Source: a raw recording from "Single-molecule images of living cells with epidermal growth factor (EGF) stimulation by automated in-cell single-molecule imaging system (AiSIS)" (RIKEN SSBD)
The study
An automated microscope found, focused and filmed living CHO-K1 (Chinese hamster ovary) cells in a 96-well plate. In the group's paper on this system, cells were serum-starved and a robot added EGF (up to 60 nM) or mock solution. Grey is inferred to be GFP-tagged human EGF receptor in the basal plasma membrane, seen by TIRF with 488 nm light. A spot can be one receptor, a cluster or unresolved neighbours.

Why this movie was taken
It is one of 33 available single-well movies from a plate-wide series made to image receptors in many wells automatically. The well (C9) is inferred from the file name. Its EGF dose or mock treatment and the time since addition are unknown; no addition is recorded during the movie. One field, 37 µm across (0.072 µm per pixel), 100 consecutive frames 33 ms apart, 0 to 3.3 s. Frames were lightly smoothed and shown at one fixed contrast, without time binning or photobleaching correction. The 8-bit scaling prevents brightness comparison between movies and may clip the brightest spots.

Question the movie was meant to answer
How are the receptor spots distributed in the basal membrane, and how do their positions, number and brightness behave over 3.3 s?

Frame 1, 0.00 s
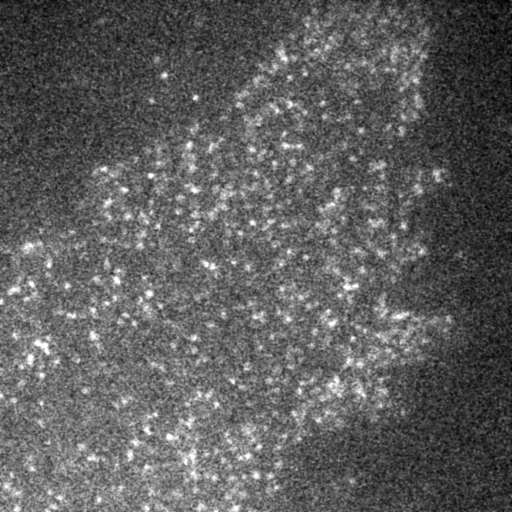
The CHO-K1 cell is displaying EGFR-GFP in the plasma membrane pressed against the glass, where TIRF excites only the lowest hundred nanometres or so. EGFR spans the membrane once; in other work, EGF binding outside favours active dimers whose kinase domains phosphorylate each other's tails, recruit adaptors such as Grb2, and later cluster and enter clathrin-coated pits. CHO cells have little or no EGFR of their own, so the tagged human receptor is probably nearly the whole population. Over 3.3 s the film can test whether receptors diffuse, pause, or disappear by bleaching or leaving the membrane. It cannot reveal a response to EGF, because the treatment is unknown.

At this moment receptors are scattered across the basal membrane as many discrete spots of uneven brightness, so some spots probably hold several receptors or close neighbours. They are denser along parts of the margin and in the protrusions, and sparser in patches of the interior, as in the close-up. Sparse patches may hold fewer receptors, or the membrane there may sit farther from the glass. The haze between spots probably mixes unresolved or fast-moving receptors with out-of-focus fluorescence. The few isolated spots beyond the margin could be receptors on thin processes or left-behind membrane. One frame cannot separate mobile from held receptors.

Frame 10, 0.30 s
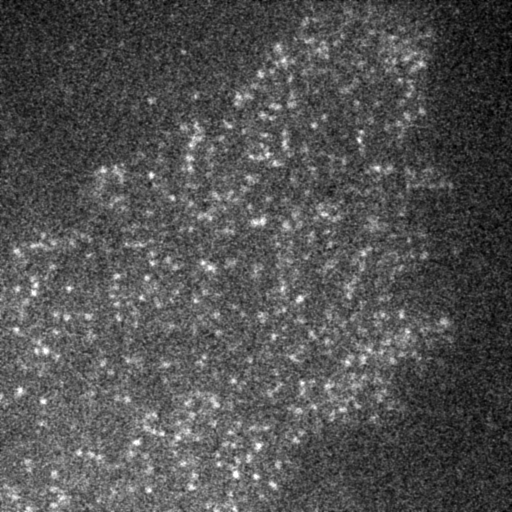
Most receptors are moving within the membrane: over 0.3 s the fine pattern of spots is largely redrawn while the cell's outline and its receptor-rich margin and protrusions stay put. In other work, EGFR diffuses at roughly 0.1 to 0.3 µm²/s, enough to travel about half a micrometre in this time, so neighbours in a crowded membrane soon lose their identity by eye. A minority barely move. One bright spot just inside the upper-left margin holds its place throughout, and a compact group in the interior stays near its site while its shape changes. These receptors may be clustered, in a coated pit, or held by the cortical cytoskeleton.

The basal membrane also dims modestly, haze included, and one bright isolated spot beyond the margin vanishes within the first 0.07 s. Photobleaching probably explains the general loss, since internalisation usually takes tens of seconds or longer. The single disappearance could instead be blinking or detachment.

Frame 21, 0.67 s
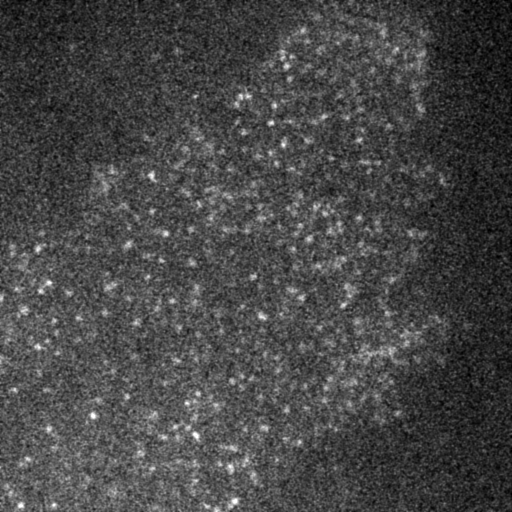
The receptors keep mixing within a nearly stationary membrane while fluorescent signal is steadily lost. Spots and haze both thin and dim over most of the cell by 0.67 s, but the outline and receptor-enriched protrusions persist, which fits ongoing photobleaching better than retraction or sudden internalisation.

Some apparent groupings are brief: a chain of receptors inside the upper-left margin breaks up by about 0.43 s, so it was probably a chance alignment or weak, temporary confinement. Other receptors are held longer. A group near the cell's left side keeps rearranging within about 2 µm until 0.60 s, then is reduced to about one clear spot, and the bright spot inside the upper-left margin remains in place.

Just outside that margin, an isolated spot holds still through 0.60 s and is gone at 0.67 s. Such abrupt loss suggests one or a few GFPs bleaching or blinking. Meanwhile a bright spot emerges in the lower-left interior, perhaps from receptors overlapping or GFP recovering from a dark state; dimerisation cannot be inferred from it.

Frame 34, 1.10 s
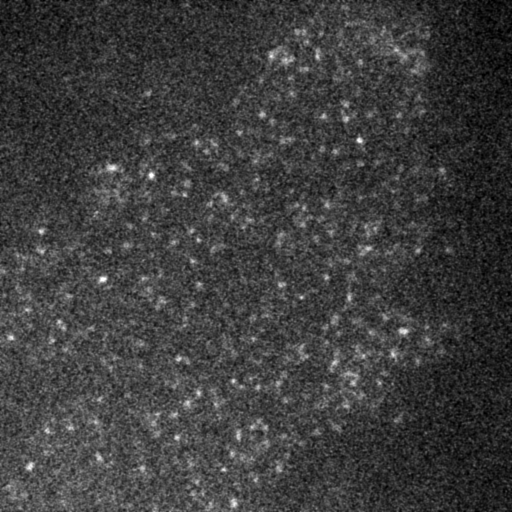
Two kinds of receptor behaviour now separate more clearly: most EGFR-GFP keeps exchanging positions, while a few sites hold receptors for at least 0.4 s. The bright spot inside the upper-left margin stays fixed, and a second, in the upper-right interior, already lit in its place since about 0.30 s, stays there to 1.10 s while becoming more prominent. Such immobility could reflect clustering, a coated pit or tethering to the cortex.

The isolated receptor just outside the upper-left margin lights up again at 0.70 s on the spot where it had gone dark for about 0.07 s, so its GFP had most simply blinked rather than bleached or detached. The signal there then flickers, shifts by a few tenths of a micrometre and leaves that place by 1.10 s.

Some receptors are held in rows rather than points. A short column in the right interior keeps rearranging along the same line, and a receptor-rich streak in the lower-right protrusion lasts to about 0.9 s before breaking into separate spots. Actin-bounded corridors or slight membrane folds are possible causes. The ring in the lower interior at 1.10 s is probably a chance arrangement.

Signal loss continues without retraction of the outline, still best explained by bleaching. The bright lower-left spot seen at 0.67 s is gone from its site, so its prominence was transient.

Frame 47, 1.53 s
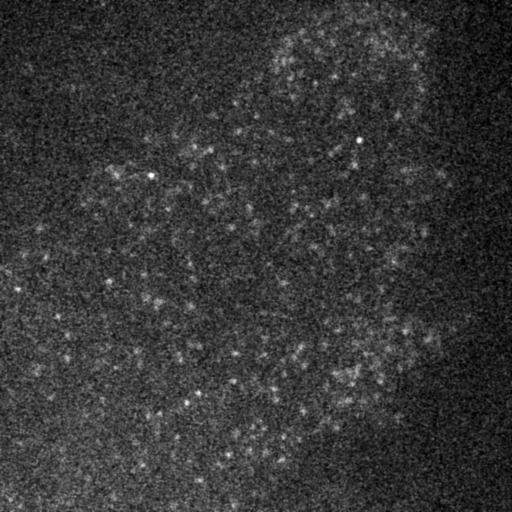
The basal membrane now shows a wider set of held receptors against a population that keeps mixing. Besides the two fixed bright sites already followed, near the upper-left margin and in the upper-right interior, a pair about 1 µm apart in the lower interior keeps its positions for the whole 0.43 s, as does a single spot beside it. A spot near the cell's centre also stays put but has faded by 1.53 s. Free receptors would probably wander several tenths of a micrometre in this time, so these are probably clustered, in coated pits or tethered to the cortex; the movie cannot say which.

Looser patterns do not last. The column in the right interior fades by about 1.33 s, so stable confinement in a corridor now looks less likely, and the lower ring has scattered, supporting chance arrangement. The protrusions remain receptor-rich and the outline stays put as most signal weakens, still consistent with bleaching.

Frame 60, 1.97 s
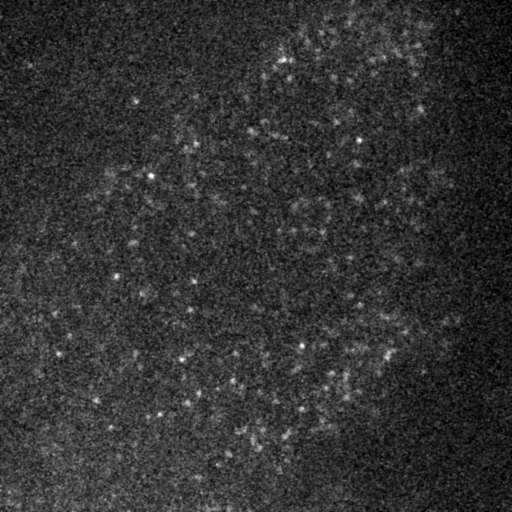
Receptors are still exchanging across the basal membrane, but the longest-lived held sites now outlast any likely chance alignment. The two fixed bright sites, just inside the upper-left margin and in the upper-right interior, remain in place, and the lower-interior pair keeps its roughly 1 µm spacing. One member of that pair goes dark at about 1.67 s and shines again in the same place by 1.77 s. So brief a gap, with no displacement, fits a GFP passing through a dark state in a receptor that never left, although a newcomer at the site is not excluded.

Elsewhere a site that looks steady is not. In the left-central interior one receptor drifts about 0.5 µm between 1.60 and 1.83 s. In the next frame it is gone and a bright spot shines about 1 µm away, where it holds through 1.97 s. A freely diffusing receptor would rarely go so far in 33 ms, so a second receptor becoming bright is likelier than one moving.

Receptors at the shoulder of the upper protrusion keep a compact bright focus. In the lower interior, an extended patch gives way to one compact bright spot by 1.90 to 1.97 s. Capture of diffusing receptors, chance overlap or GFP recovery could explain these; none demonstrates dimerisation. The outline holds while overall signal declines.

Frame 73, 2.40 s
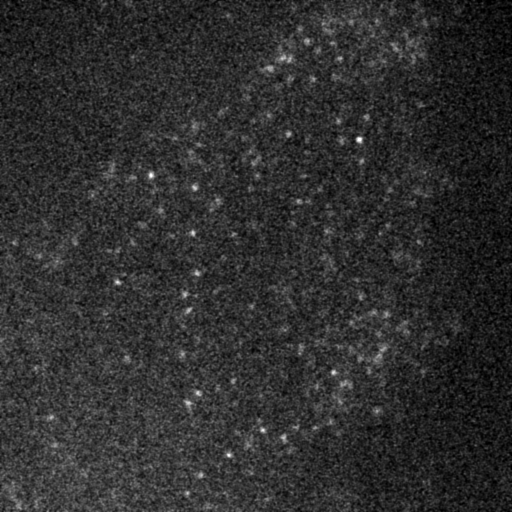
Receptors are held here to different degrees, some fixed and some roaming a small area. The two bright sites, near the upper-left margin and in the upper-right interior, stay fixed, and the lower-interior pair keeps its roughly 1 µm spacing with both members lit. The single receptor spot beside that pair, held in place for over a second, goes dark without moving within about 0.1 s, by 2.40 s. That is the abrupt loss expected of one or a few GFPs bleaching or blinking, not of a receptor escaping.

The left-central spot behaves differently. It is dark from about 2.10 to 2.17 s, returns at 2.20 s about 0.3 µm away, and then moves a further 0.4 µm by 2.40 s. Loose confinement of a blinking receptor, or replacement by a neighbour, would both fit.

Several weaker receptor spots strung above the pair through the left-central interior hold position throughout, and another steadies near the top of that group from about 2.20 s. A shared cytoskeletal support is possible, but so is chance alignment.

A compact spot beside the lower-right protrusion fades and loses its shape by about 2.10 to 2.17 s. Receptors at the upper protrusion's shoulder remain concentrated, now spread along the margin. Elsewhere receptors keep mixing beneath an unchanged outline.

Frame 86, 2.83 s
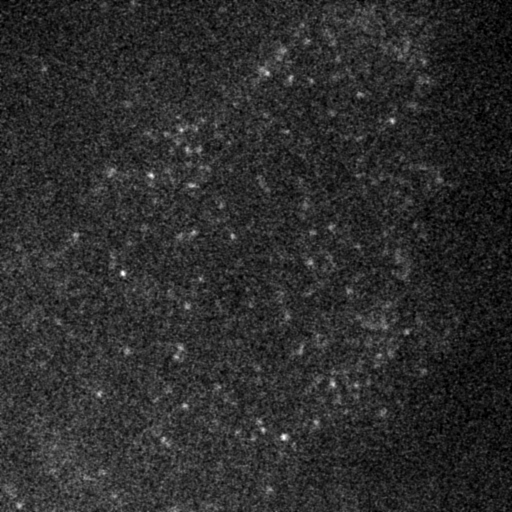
Receptor sites that had seemed equally stable now part ways. The bright site inside the upper-left margin still holds its receptors, but the one in the upper-right interior fades over about 0.17 s, from 2.40 to 2.57 s, passing through intermediate brightness while staying in place. Fading without displacement fits bleaching or blinking, probably of more than one GFP, better than escape by diffusion. A weaker signal returns within about 0.2 µm from 2.67 s, either a GFP leaving its dark state or a newcomer. A spot appearing nearly 3 µm away at 2.73 s is probably a different receptor.

The lower-interior pair alternates. Its left member is dark from 2.43 to about 2.53 s and then shines again at the same site, while the right member stays lit until 2.57 s and is dark from 2.60 s onward. Blinking explains the first well; the second could be bleaching or a longer dark state. Both sites keep their positions for as long as they shine.

The left-central receptor spot drifts only slightly until 2.60 s, dims, and is lit about 0.7 µm away by 2.70 s, where it holds. This could be a hop between confining sites or replacement by a neighbour, and makes a single fixed anchor less likely.

Near the lower margin, another receptor spot stays fixed and has become clearly brighter by 2.70 s. Elsewhere receptors keep mixing beneath a steady outline.

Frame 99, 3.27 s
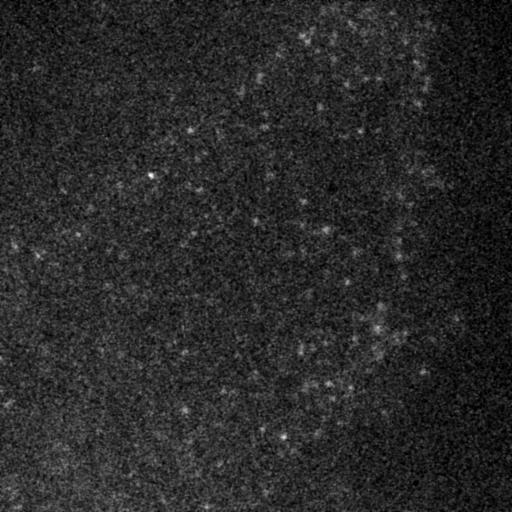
EGFR-GFP ends the film as it began: most receptors keep mixing, a few remain held, and the protrusions stay receptor-rich as signal falls. The site inside the upper-left margin has kept its place to within about 0.02 µm for the whole 3.3 s, the strongest case here for anchorage. Its brightness has fallen little while the cell's signal above its surroundings has dropped by about 70%. A cluster of GFPs bleaching independently would have faded with the rest, so one long-lived GFP, resupply of receptors, or a bright particle on the glass fits better than a large stable cluster.

The site near the lower margin dims at about 2.93 to 2.97 s and brightens in place by 3.07 s, as blinking, receptor exchange or focus noise would allow. Other held receptors disappear from view: the left-central spot by 3.00 s, the newer upper-right spot by 3.07 s and one in the left interior by 3.13 s. Bleaching or a dark state is likely, though release is possible. The surviving member of the lower-interior pair, fixed for most of the film, now shifts about 0.3 µm, suggesting release, loose confinement or a neighbour taking its place.

The clear spots, fallen from roughly 390 to 60 since the start, therefore probably mean fewer fluorescent GFPs, not receptor removal. The outline stays put. Mixed mobility is clear, but without a known EGF dose, dimerisation or signalling cannot be inferred.

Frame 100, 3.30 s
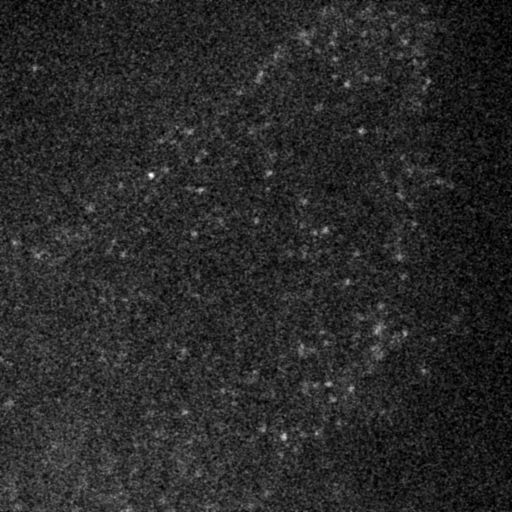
The receptor population does not change visibly in this last 33 ms, a single camera exposure. At the diffusion rates reported for EGFR in other work, a free receptor would move only about 0.1 to 0.2 µm in that time, so most clear spots, mobile or held, should be found again almost where they were, and they are. Staying put over this step therefore says nothing about anchorage. The case for held receptors rests on the longer record, as at the site inside the upper-left margin, which is still bright, and the one near the lower margin, which also keeps its place.

Fainter receptors in the interior and along the upper margin come and go, and one in the lower-left interior dims. With so few photons per GFP, this is no more than frame-to-frame flicker, so it need not mean binding, release or internalisation. The outline and receptor-rich protrusions are unchanged.

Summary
EGFR is a single-pass membrane receptor. In other work, EGF favours active dimers that recruit adaptors, cluster and enter coated pits. This CHO-K1 cell carries EGFR-GFP across its basal membrane, densest at the margin and in the protrusions at 0 s. By 0.30 s most of the fine receptor pattern is redrawn within a stationary outline, as expected for lateral diffusion. The pattern decorrelates as if mobile receptors diffuse at roughly 0.3 µm²/s, close to published values for EGFR-GFP in CHO membranes (0.11 and 0.38 µm²/s, PMC6650801).

A minority of receptors stay held: about 10 to 20% of clear spots keep within 0.2 µm for 0.4 s. One site just inside the upper-left margin keeps its place to about 0.02 µm for all 3.3 s. Another, in the upper-right interior, holds from about 0.30 to 2.40 s and then fades in place over some 0.17 s. The lower-interior pair stays 1 µm apart while its members blink. The left-central signal is not fixed; it moves, blinks and reappears within an area about 1 µm across. Coated pits, cortical tethering or clustering could hold receptors. In MCF-7 cells, EGFR switches between free, confined and immobile states, the immobile ones lasting about a second and often in coated pits (PMC4648588).

Clear spots fall from about 390 to 60, and signal above the surroundings drops by about 70% with a time constant near 1.2 s. Photobleaching probably explains most of this, because neither cell retraction nor a sudden wave of internalisation is seen.

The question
The movie answers the question partly. Distribution is clear: receptors are scattered unevenly and remain enriched at parts of the margin and in the protrusions (0, 1.97 and 3.30 s). Positions are mixed: most receptors exchange, shown best by 0 to 0.30 s, while a few sites persist, shown by the upper-left site throughout. Visible spot number and overall brightness clearly fall between 0 and 3.30 s, although individual sites flicker or recover. Receptor number itself remains unknown, because bleaching, blinking and overlap are not separated. The diffusion estimate is an average over the central cell that blinking could inflate; spot composition was not resolved. With treatment unknown, the movie says nothing about an EGF response.

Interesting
1. Receptor sites can go dark and light again in place. In the lower-interior pair, one member was dark from about 1.67 to 1.73 s and the other from 2.43 to 2.53 s, each returning at its own site. One GFP may blink, or a site may outlast individual residents. Confidence in the events is high, in exchange low. Two-colour EGFR labelling with a coated-pit or actin marker would test this.

2. The left-central receptor may have hopped about 0.7 µm between confining sites (2.60 to 2.70 s). Confidence is low, since the signal dims during the move and a neighbour could have replaced it, as probably happened there between 1.83 and 1.87 s, when a spot lit 1 µm away within one frame. Sparse labelling with photostable dyes and faster tracking, with and without actin disruption, would decide.

3. The protrusions keep their receptor signal longer than the interior. Clear spots at the end are about a third as dense as at the start in the upper protrusion and a sixth in the lower-right one, but less than a tenth in the left and central interior. Closer or folded membrane could explain this, or unbleached receptors diffusing in from the upper surface. Confidence in the pattern is moderate, in the cause low; uneven illumination could contribute. A membrane-dye reference, illumination map and regional bleaching would separate these.

4. The upper-left site hardly dims while the population loses most of its signal. One long-lived GFP, continual resupply, or a fluorescent particle on the glass could do this; a cluster of independently bleaching GFPs probably could not. Confidence in the steadiness is moderate, because its peak is clipped, and in the cause low. Deliberately bleaching the site and watching for recovery would separate them.

